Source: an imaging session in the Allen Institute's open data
# In one mouse, VIP cells of the visual cortex cared more about rousing than about running

VIP interneurons are known as the cells that tell the visual cortex that the animal is running. In the mouse described here, that was only partly true. It could sprint at 50 cm/s while its VIP population rose only a little above the resting level. Yet when it roused after a few minutes of stillness and set off at a modest pace, VIP cells in two visual areas surged together for about ten seconds. A minority of them, mostly in the upper 150 µm, reversed the usual rule: they were active in the pauses and shut off when running began.

The population was also held down by familiar pictures and released when the pictures stopped. This account follows both influences, from the body and from the screen, through one 75-minute session in one mouse.

## The circuit and the experiment

VIP cells are inhibitory neurons named for the vasoactive intestinal peptide they make. Their main targets are other inhibitory neurons, the somatostatin cells, which inhibit pyramidal cells and also inhibit VIP cells in return. In the standard model, running releases acetylcholine, acetylcholine excites VIP cells through nicotinic receptors, and pyramidal cells are freed from inhibition (Fu et al., 2014). In one survey about 80% of VIP cells responded to locomotion, although the downstream effects were less simple than the model predicts (Pakan et al., 2016).

The mouse was a 201-day-old male whose VIP cells made the calcium indicator GCaMP6f. A two-photon microscope recorded eight planes at once, about 11 times a second. Four lay in primary visual cortex (V1, 75 to 274 µm deep) and four in the neighbouring lateromedial area (LM, 81 to 306 µm), spanning roughly layers 1 to 3. They held 130 distinct cells with usable signals, 62 in V1 and 68 in LM. Activity is given as ΔF/F, the percentage by which a cell's fluorescence exceeds its quiet baseline.

The mouse had been trained to report changes among eight natural images and had seen them in 43 earlier sessions. This was its first passive session, with no reward on offer, and only its second with omitted images. For an hour, an image flashed for 0.25 s every 0.75 s. The image changed 358 times and was left out 175 times. Five minutes of blank grey screen came before and after, and a 30-second film, shown ten times, ended the session. The mouse was head-fixed on a wheel and ran for 35% of the image hour.

## 1. The first run after a rest recruits five times more activity

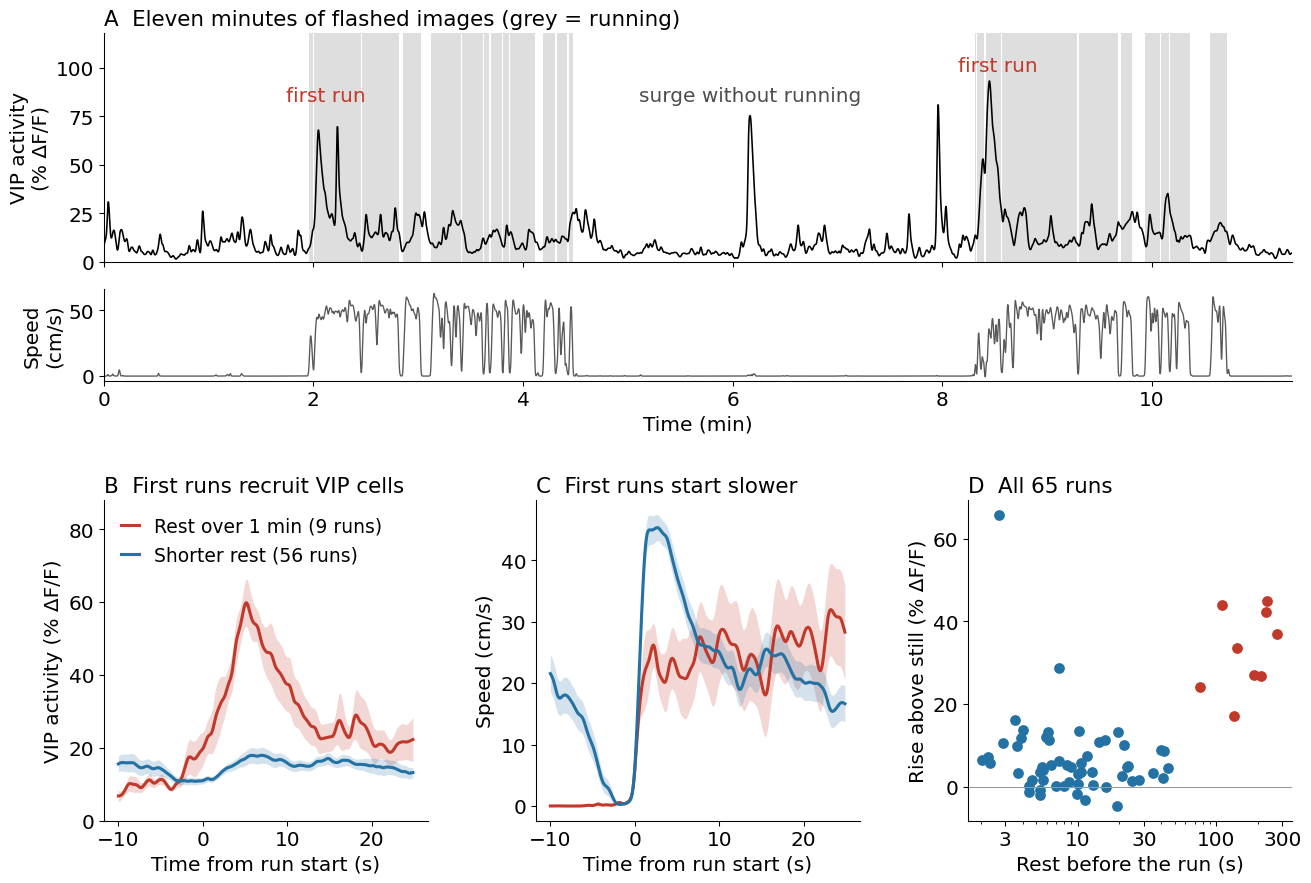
During the images the mouse made 65 runs longer than four seconds. Nine followed a long rest, of 76 to 274 s. Over the first ten seconds of these runs, the VIP population rose 33% ΔF/F above its level in stillness. In the other 56 runs, which followed pauses of 45 s or less, it rose by only 7%. The first runs were the slower ones, averaging 22 cm/s against 34. Both areas showed the difference, and 128 of the 130 cells leaned the same way. (Bands in the figures show standard errors across runs or trials.)

The response was slow and self-limiting. It peaked about 5 s after the wheel began to turn and had fallen by half at 11 s. At a matched speed of 35 to 48 cm/s, activity stood at 42% ΔF/F in the first 15 s after setting off, 26% over the next half minute, and 15% thereafter. The still level was 9%. Speed itself was a poor guide: 127 cells were more active at 15 to 30 cm/s than in sprints above 48 cm/s.

The pupil widened more on first runs, but about 70% of the effect of rest remained after allowing for pupil size, speed, eye movements, brain motion and time in the session. The only two long rests outside the image hour also ended in large responses. There are limits, however. The one-minute dividing line was drawn after seeing the data, and shorter rests showed no graded build-up. The largest response of the hour came after a pause of just three seconds, so a long rest is not required.

A plausible mechanism is that VIP cells report the transition into an aroused state more strongly than the state itself. They carry nicotinic receptors and receive noradrenergic input, and both transmitter systems become active as the pupil dilates (reviewed by Larsen and Waters, 2018). Release might be greatest on rousing, or the receptors might desensitise and need a minute to recover. Both are guesses. Either could give the cortex a brief spell of disinhibition just as the animal re-engages with its surroundings.

## 2. Much of the activity comes in rare surges shared by both areas

Single VIP cells were quiet during the images. The median cell produced 2.3 detectable calcium events a minute, and most produced between 0.4 and 11. These counts are lower bounds, since dim cells yield fewer events.

Against this background, the population surged above 35% ΔF/F on 36 occasions. It never reached that level when the cells' records were shifted in time relative to one another. A typical surge lasted 5 s and brought 40% of the cells into the top twentieth of their own range. The seconds around the surge peaks made up 4% of the hour but held 32% of the median cell's event activity. That share was 38% in the most superficial cells and 24% in the deepest.

The surges crossed the border between areas. Mean activity in V1 and LM correlated at 0.85. Two cells in different areas were almost as alike (median correlation 0.23) as two cells in the same area (0.26 to 0.27). This points to a common, widely broadcast input.

Fifteen surges came within 45 s of a first run, periods that covered only 12% of the hour. Twelve occurred with the wheel essentially still, and in seven of those the pupil widened by 7 to 29%. Some may have been rousings that never became runs, or movements the wheel cannot sense. Speed, with its peak effect at a moderate pace, predicted 17% of the population's variance in held-out stretches of time. The pupil's size and recent widening predicted about a third, and running added little to that. Much remains unexplained.

## 3. Some superficial VIP cells are switched off by running

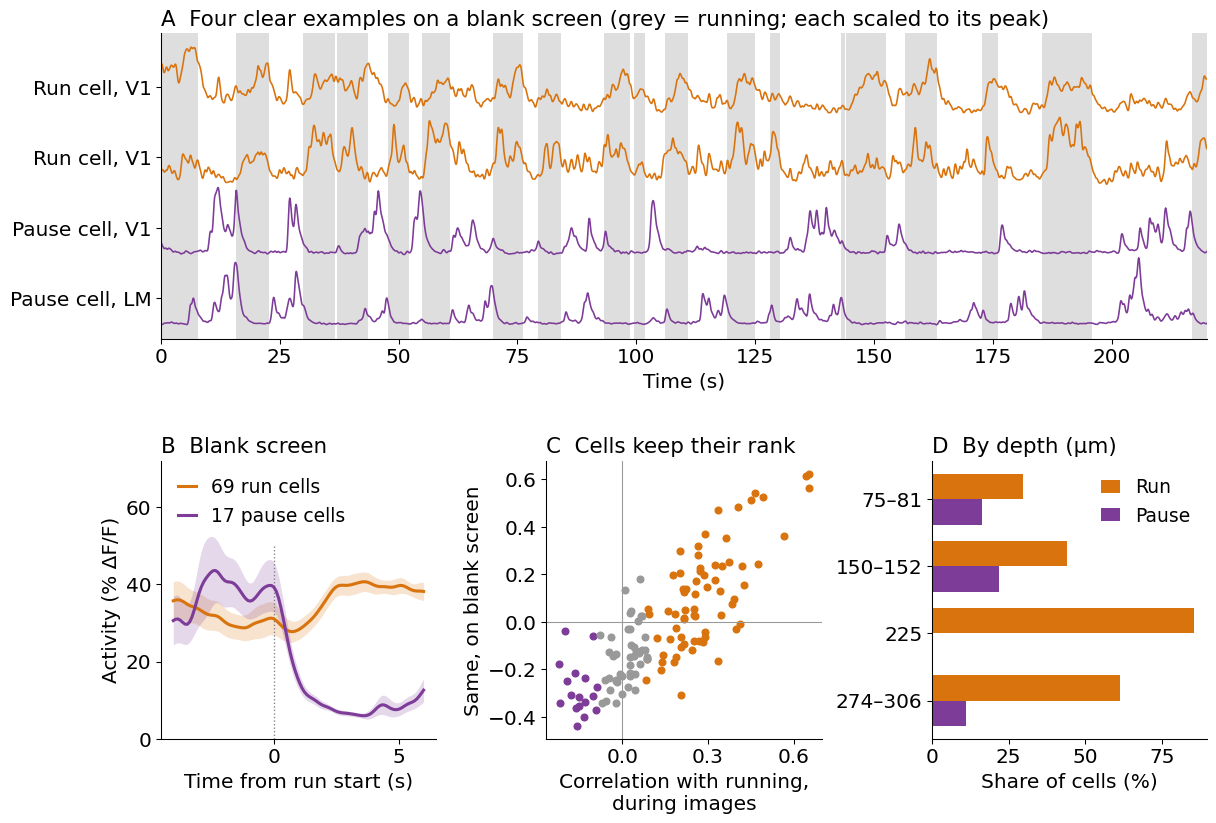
The population average hides opposite behaviours. During the images, 69 cells (53%) were reliably more active while the mouse ran, and 17 (13%) were reliably less active. They are called run cells and pause cells here, although they form the two ends of a continuum.

The later blank screen gave an independent test, because the mouse then alternated between short sprints and stops. All 17 pause cells again preferred the stops. Their activity collapsed within about a second of each start, and their calcium events during running fell to 14% of the level in stillness. Each cell's coupling to running during the images predicted its coupling on the blank screen, with a correlation of 0.81 across cells. On that screen 40 cells were reliably suppressed by running and only 27 were excited. The two effects cancelled, leaving the population average uncorrelated with speed (−0.01).

Pause cells were not simply slipping out of focus when the animal moved. They produced large, sharp transients during stops, and their baseline barely shifted. Their preference was not absolute, though. They joined in the population surges. In the opening blank period 100 cells rose with running and only two fell, but that running was largely confined to the session's first 80 s, which began with its highest activity. General arousal may lift nearly all VIP cells, with the opposition appearing once the animal is already alert.

Depth mattered in both areas. Run cells made up 77% of the cells at 225 µm and below, but only 37% of those above. Fifteen of the 17 pause cells lay at about 150 µm or shallower, as did 60% of all cells.

Other work offers a candidate identity. Bugeon et al. (2022) found that VIP types in V1 were more active during running, except for a reelin-expressing type, thought to belong to layer 1, which did the opposite. Across interneuron types, such preferences tracked the balance of excitatory and inhibitory acetylcholine receptors. The pause cells could include that type, but most lay below layer 1, and no molecular markers were measured here.

## 4. A missing image releases nearly every cell, by an amount that depends on behaviour

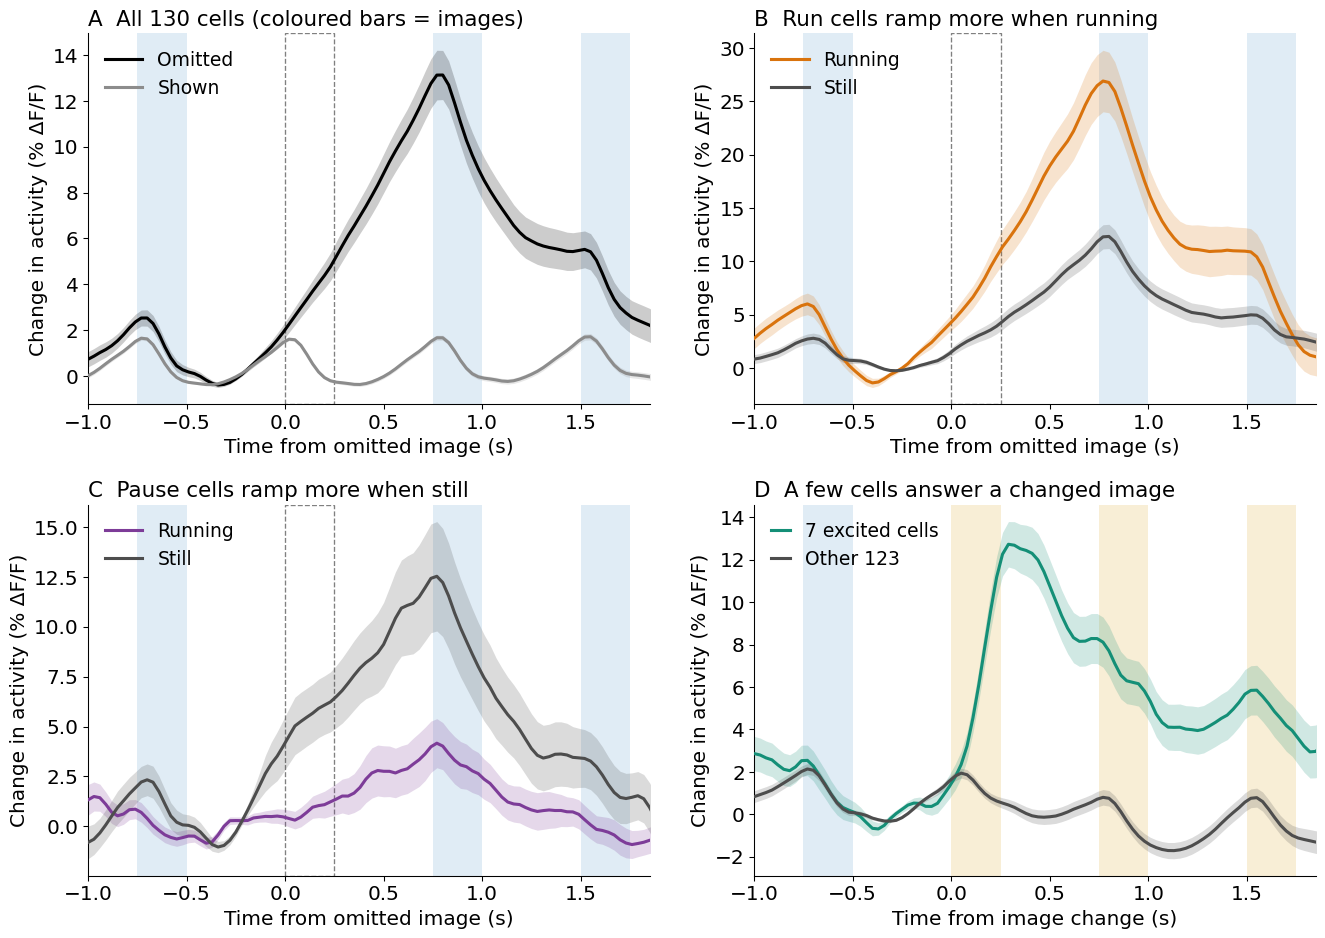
Familiar images suppressed VIP cells. Average activity fell after a repeated flash in 88 cells and rose in two. It began to recover about a quarter of a second before the next flash, giving a small sawtooth of 2% ΔF/F. When a flash was omitted, the recovery carried on, gaining 13% by the time the next image arrived and cut it off. In all, 124 cells (95%) rose reliably during omissions, and none fell. Such ramps are well known in mice performing the task (Garrett et al., 2020). Here they needed neither reward nor licking.

The ramp passed smoothly through the moment when the image was due, with no added burst. Its size in the population did not depend on which image was missing. It was also unreliable in single cells: a typical cell stood clearly above its usual fluctuations on only 17% of omissions. All this suits a gradual escape from inhibition better than a sharp error signal. Electrical recordings in the same task likewise show uninterrupted ramps in visual cortex (Nitzan and Buzsáki, 2025).

Behaviour decided which cells carried the ramp. In the still mouse, run cells and pause cells responded equally, at 10% ΔF/F averaged over the ramp. During running, the response of run cells doubled to 20%, while that of pause cells shrank to 3%. The same gap in the visual stream therefore engaged a different mix of VIP cells in the two states. A simple explanation is that the gap removes inhibition from all of them, exposing whatever drive each is receiving at that moment.

In both areas ramps were larger in the two deeper planes, peaking at 14 to 21% against 7 to 12% above. Their timing followed no common rule. In V1, cells reached half their peak 0.48 s after the missing image at the top plane and 0.26 s after it at the bottom plane. In LM the order was reversed, less consistently, at about 0.3 and 0.46 s.

## 5. A few deep cells respond when the picture changes

Seventeen cells responded more to a changed image than to a repeated one. Fifteen were among the 52 cells at 225 µm or deeper, and only two were among the 78 above. In ten of the 17, the change mainly cancelled the usual suppression or gave a small, uncertain rise. The other seven were clearly excited, and six of these were in LM (panel D above).

The seven rose by 10% ΔF/F on average and were halfway to their peak 0.15 s after the image appeared. The second flash of the same image no longer lifted them as a group. Five preferred some images over others. The 17 cells together identified the new image on 33% of held-out changes, against 12.5% by chance and 23% for the other 113 cells combined. The more widespread effect of a change was a slight, delayed dip: one to two seconds later, 24 cells were below their usual level and three were above it.

Garrett et al. (2020) found that novel images excite VIP cells while familiar ones suppress them. These few deep cells had an excitatory response even after 43 sessions with the same pictures. They may receive enough input from image-selective pyramidal cells to outweigh inhibition, until that input adapts on repetition.

## 6. The end of the images reveals a sustained suppression

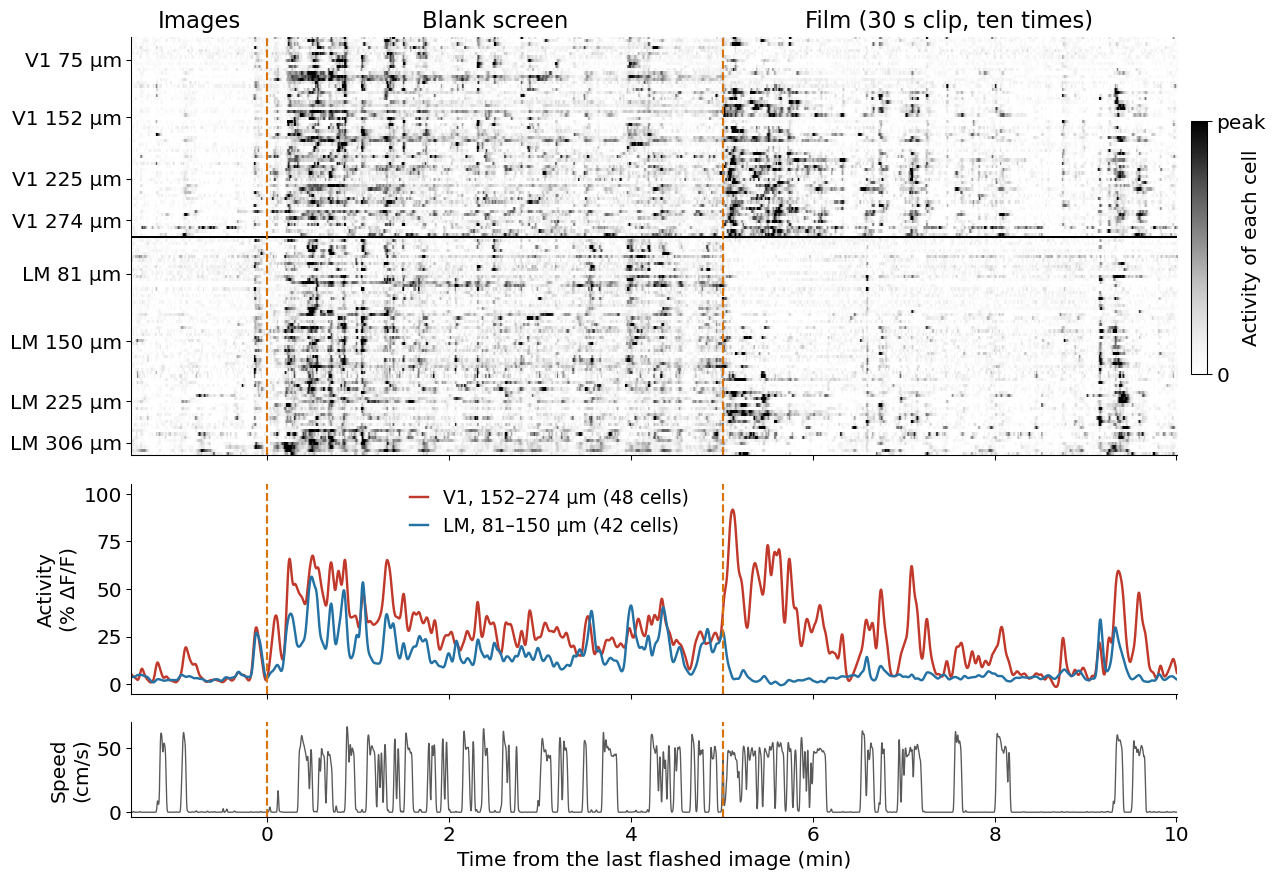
The small sawtooth greatly understates how firmly the images held VIP cells down. With the mouse still, the population averaged 8% ΔF/F in the last ten minutes of images and 27% on the blank screen that followed. Activity was higher in 125 of the 130 cells. Pupil size does not explain this, since at matched diameter the values were 10% and 26%. The reverse happened when the images first began, as activity in the still mouse halved from 18% to 9%.

The release came in stages. Activity averaged 16% ΔF/F for the first 12 s after the last flash. It then jumped to 48%, some eight seconds before the mouse broke into sustained running, and settled to 23% over the following minutes. This happened only once, so the jump may reflect the animal's reaction to the empty screen.

Strong visual stimuli are known to recruit somatostatin cells and suppress VIP cells, which prefer low contrast (Millman et al., 2020). If that inhibition is at work here, half-second gaps are too short for VIP cells to escape it, but one missed flash is nearly enough. In the still mouse an omission lifted the population from 9% to 20%, close to its settled level on the blank screen.

## 7. A film pulls V1 and upper LM apart

After rising and falling together for over an hour, the two areas separated when the film began. Between the 50 s before and after its onset, V1 cells at 152 to 274 µm went from 25% to 56% ΔF/F, with 42 of 48 increasing. LM cells at 81 to 150 µm fell from 19% to 3%, with 37 of 42 decreasing. Their activity halved within about 3 s. The split was not purely by area: the topmost V1 cells changed little, and LM cells rose at 225 µm but fell at 306 µm. Over the whole film, the correlation between the areas was 0.46, down from 0.77 on the preceding blank screen.

The mouse ran more as the film started, but that does not explain the silence in upper LM. Those cells averaged 5% ΔF/F during the film whether it ran or stood, against 18 to 20% on the blank screen. The V1 rise belonged mostly to the first two showings, when the mouse ran almost without a break. In later runs these cells averaged 34%, close to their 32% in blank-screen runs, though with more sharp transients. In the still mouse the film lowered them from 30% to 9%. Running thus mattered far more to them during the film than on the blank screen. In stillness the film held the whole population as low as the flashed images had.

The cells also followed the film's content. After allowing for running and pupil size, 103 cells repeated their time course across showings more than chance would allow, though loosely, with a median correlation of 0.17 between showings.

One guess is that moving scenes deliver both excitation and inhibition to VIP cells. Running would offset the inhibition in V1, while inhibition wins in upper LM. But only one site was imaged in each area, and the two sites may have viewed different parts of the film. The difference could belong to the places sampled as much as to the areas.

## How far this goes

These are calcium signals from one animal, and the first-run result rests on nine events. Somatostatin cells, pyramidal cells and neuromodulators were not recorded, so every mechanism above is an inference.

The focus also appears to have drifted, changing the resting brightness of about half the cells by more than 20%. Largely different cells seemed active in the two blank periods, but that difference tracked the brightness change and is probably an optical effect. The first-run response, the omission ramp, the blank-screen release and the depth gradient in running preference all held in the 47 most stable cells. Fluorescence changes in the surrounding tissue were too small to account for the first-run and omission responses.

In this mouse, then, VIP cells carried at least three separable influences: a shared surge on rousing, a cell-specific preference for running or pausing, and a sustained suppression by the images. Knowing whether the animal was running said little about them without also knowing how long it had rested, which cell was in question, and what was on the screen.

